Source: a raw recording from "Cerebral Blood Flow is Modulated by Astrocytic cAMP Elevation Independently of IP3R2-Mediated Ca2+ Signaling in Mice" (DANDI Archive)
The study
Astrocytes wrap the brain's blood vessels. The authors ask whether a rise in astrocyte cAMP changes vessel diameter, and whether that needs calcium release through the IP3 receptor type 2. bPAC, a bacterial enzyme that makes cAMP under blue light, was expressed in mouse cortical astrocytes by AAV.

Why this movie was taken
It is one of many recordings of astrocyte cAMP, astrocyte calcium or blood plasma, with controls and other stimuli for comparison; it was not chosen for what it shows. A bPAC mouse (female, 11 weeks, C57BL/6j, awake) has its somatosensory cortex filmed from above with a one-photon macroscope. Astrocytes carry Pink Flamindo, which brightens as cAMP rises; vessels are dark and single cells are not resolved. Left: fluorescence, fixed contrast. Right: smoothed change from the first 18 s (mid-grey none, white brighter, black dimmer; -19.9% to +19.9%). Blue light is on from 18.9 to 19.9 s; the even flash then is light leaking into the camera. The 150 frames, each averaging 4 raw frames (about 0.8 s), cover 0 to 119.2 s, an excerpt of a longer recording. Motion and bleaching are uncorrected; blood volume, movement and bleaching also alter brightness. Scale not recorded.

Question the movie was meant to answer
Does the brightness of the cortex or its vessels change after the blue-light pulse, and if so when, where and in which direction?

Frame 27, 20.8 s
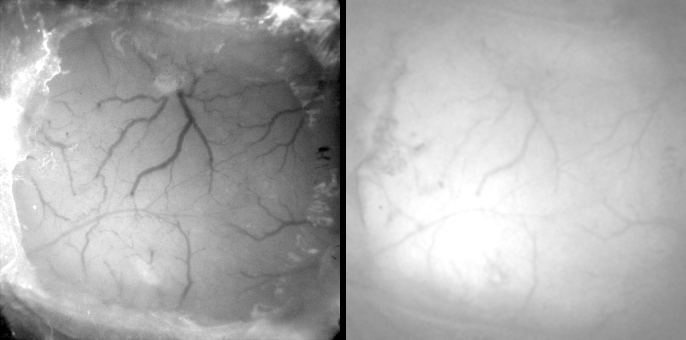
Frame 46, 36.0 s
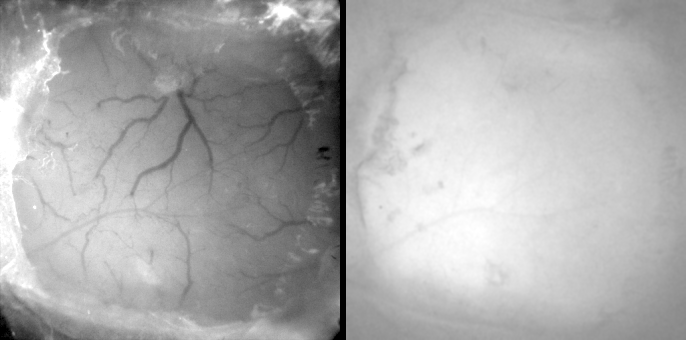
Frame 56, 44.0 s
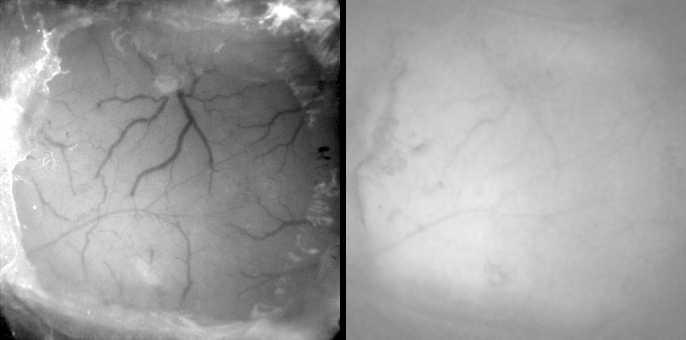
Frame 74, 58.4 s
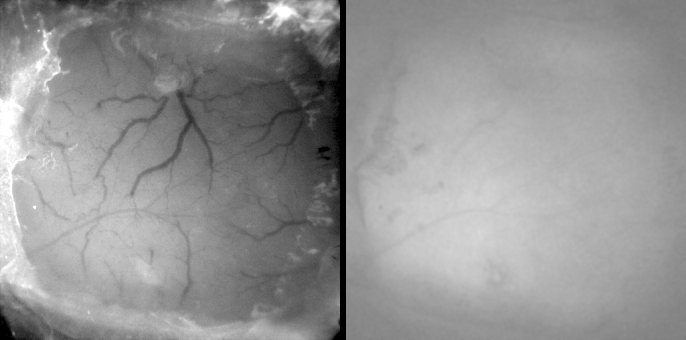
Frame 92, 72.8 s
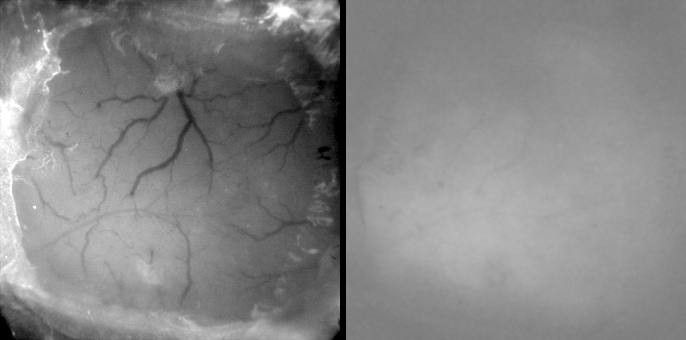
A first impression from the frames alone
Presumed artery widens for over a minute after a 1 s pulse and recovers alongside the astrocyte cAMP signal, while presumed veins barely widen. Seen: the arching vessel turns darker than adjacent tissue by 20.8 s, stays so through most of 23-58 s, and fades as the tissue fades. The notes measure its profile as about 10% wider at 20.8-23 s, 15-20% at 24-26 s, about 5% at 80-96 s and near rest after 98 s, with the central tree widening only 1-3%. Brighter tissue alone would add contrast but should not broaden the profile. Inference: the artery dilates for as long as cAMP is raised, so astrocytes could be sustaining a relaxed tone. Established: blue light alone can dilate arterioles but not veins, so the artery-only pattern does not separate the two causes.

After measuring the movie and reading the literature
Artery seems wider mostly because sensor glows brighter
After a one-second blue-light pulse, an artery-like vessel looks darker and up to 17% wider for over a minute, but a model in which only the light behind a vessel of fixed width brightens reproduces most of the change, so this movie does not show that astrocyte cAMP holds the artery open.

The tests this claim needs most, vessel width with labelled plasma and matched mice without bPAC, cannot be run on these recordings, and the one that can came out against it.

An arching vessel crosses the lower cortex and looks like an artery. After a 1 s blue pulse in a mouse whose astrocytes make cAMP under light, it stands out darkly against brightening tissue. The first reader took it as an artery held open while cAMP is high.

The appearance is real. Contrast rises from about 1.4% to 2.5% and is still 1.9% at 64-80 s, far outside shifted-path nulls. Fitted width is up 17% (CI 8-27%) at 23-27 s, about 12% to 60 s, and still 5% at the end; darker, presumed venous vessels widen 0-3%. Prolonged darkening recurs in 4 of 4 other bPAC movies, but from only two mice in all. Whole-minute widening is clear in 1 of 3 recordings of this arch.

The explanation is weaker. The vessel is seen as a shadow in the sensor's own light. If some camera signal is constant, a brighter sensor deepens every shadow. The anaesthetised recording of this mouse behaves so in 5 of 5 vessels, arteries and veins alike, without delay (R2 0.95-0.98). The reader argued that brightness cannot widen a shadow. For this faint vessel it can: static light plus brightening tissue, with no change of vessel, gives nearly the observed width in 3 of 3 recordings. Calibrated only on the anaesthetised movie, it predicts 9-13.5% of the 17% peak and 8-12% of the later 12%. This does not exclude dilation, because a dilation proportional to cAMP would look the same, and the anaesthetised vessel might itself dilate.

Some things remain unexplained. The arch is darker than that calibration predicts, and awake veins deepen less than anaesthetised ones, so blood volume or oxygenation probably changes too. An early extra darkening exceeds all null blocks in 2 of 10 artery segments, the thin branch here and one artery in another mouse, but not in the arch. A brief dilation needs no cAMP: awake control mice showed about 18% arteriole dilation under blue LED, ascribed to startle (PMC10487464), and blue light dilates arteries but not veins in naive mice (PMC5290324). The one control movie shows faint darkening.

The source paper could not be read; its title already states that astrocytic cAMP modulates cerebral blood flow. Seen: a darker, apparently wider artery. Untested: dilation itself, and cAMP as its cause.

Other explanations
A. Minute-long arterial dilation sustained by astrocyte cAMP (about 12%). For: contrast exceeds the anaesthetised prediction; artery and vein diverge in awake movies; width still +5% at the end. Against: gain model reproduces the width; smoothed arch darkening first drops below half its early value at 32 s while tissue does so at 71 s (a noisy crossing in one vessel); whole-minute widening in 1 of 3 recordings and 0 of 2 in the other mouse.
B. Brief dilation from startle or direct light, without cAMP, on top of the gain effect (about 45%, can coexist with the main explanation). For: 2 of 10 artery segments exceed the null at 21-29 s; one control movie darkens weakly; PMC10487464 and PMC5290324 report such dilation. Against: the arch is inside the null (-0.14 and -0.23 against block mean -0.09, SD 0.15; 5 of 26 blocks lower), as are most segments.
C. Venous blood brightening by extra oxygen, so veins rise less. Fits awake movies; untested, since only one colour was recorded.
D. Motion or focus: centre shift under 0.1 px; slow focus change could explain the residual +5%.
E. Noise: rejected for darkening.

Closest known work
PMC10487464 (opened, passages), the nearest: awake mice, thinned skull, blue LED, labelled plasma. Arterioles dilate 14.5% with astrocyte Opto-a1AR and 17.9% in control mice, lasting about 10 s, ascribed to startle. Same preparation and direction; differs in using Gq/calcium, 3 s light and labelled plasma, with no minute-long tail in the passages read.
PMC5290324 (opened, passages): blue light dilates surface arteries, not veins, in naive mice. Same artery-only pattern; no cAMP tool.
PMC4468581 (opened, passages): astrocyte ChR2 gives a fast transient flow rise under anaesthesia; not cAMP, not diameter.
PMC5544736 (abstract only): Pink Flamindo sensor.
Left as new: only a possible minute-long duration, which this movie does not establish.

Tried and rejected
Withdrawn from my first draft: 'early arch dilation is shown because 23-27 s is darker than 32-40 s at equal gain'. That pair was the most favourable; against 26 blocks the arch does not stand out. Withdrawn: width as a safe measure. Rejected: noise, drift, display scaling. Not upheld: lag test, since detrended correlation in awake movies peaks at zero lag (0.63-0.69), as shared movement or gain would give. Unusable: thin-branch width. One run failed on a naming bug and was repeated. Cannot be run here: labelled plasma; matched bPAC-free mice (1 control movie only, tissue change under 2%, so no gain effect to compare); two-colour oximetry; known camera offset.
Processing: averaging 4 frames cannot make a minute-long change. The 512 to 340 px resize and optical blur leave the arch about 2.8 px wide at half maximum, so width is blur-limited. The smoothed right panel was not used for width. The excerpt ends at 119 s, so full recovery cannot be judged.

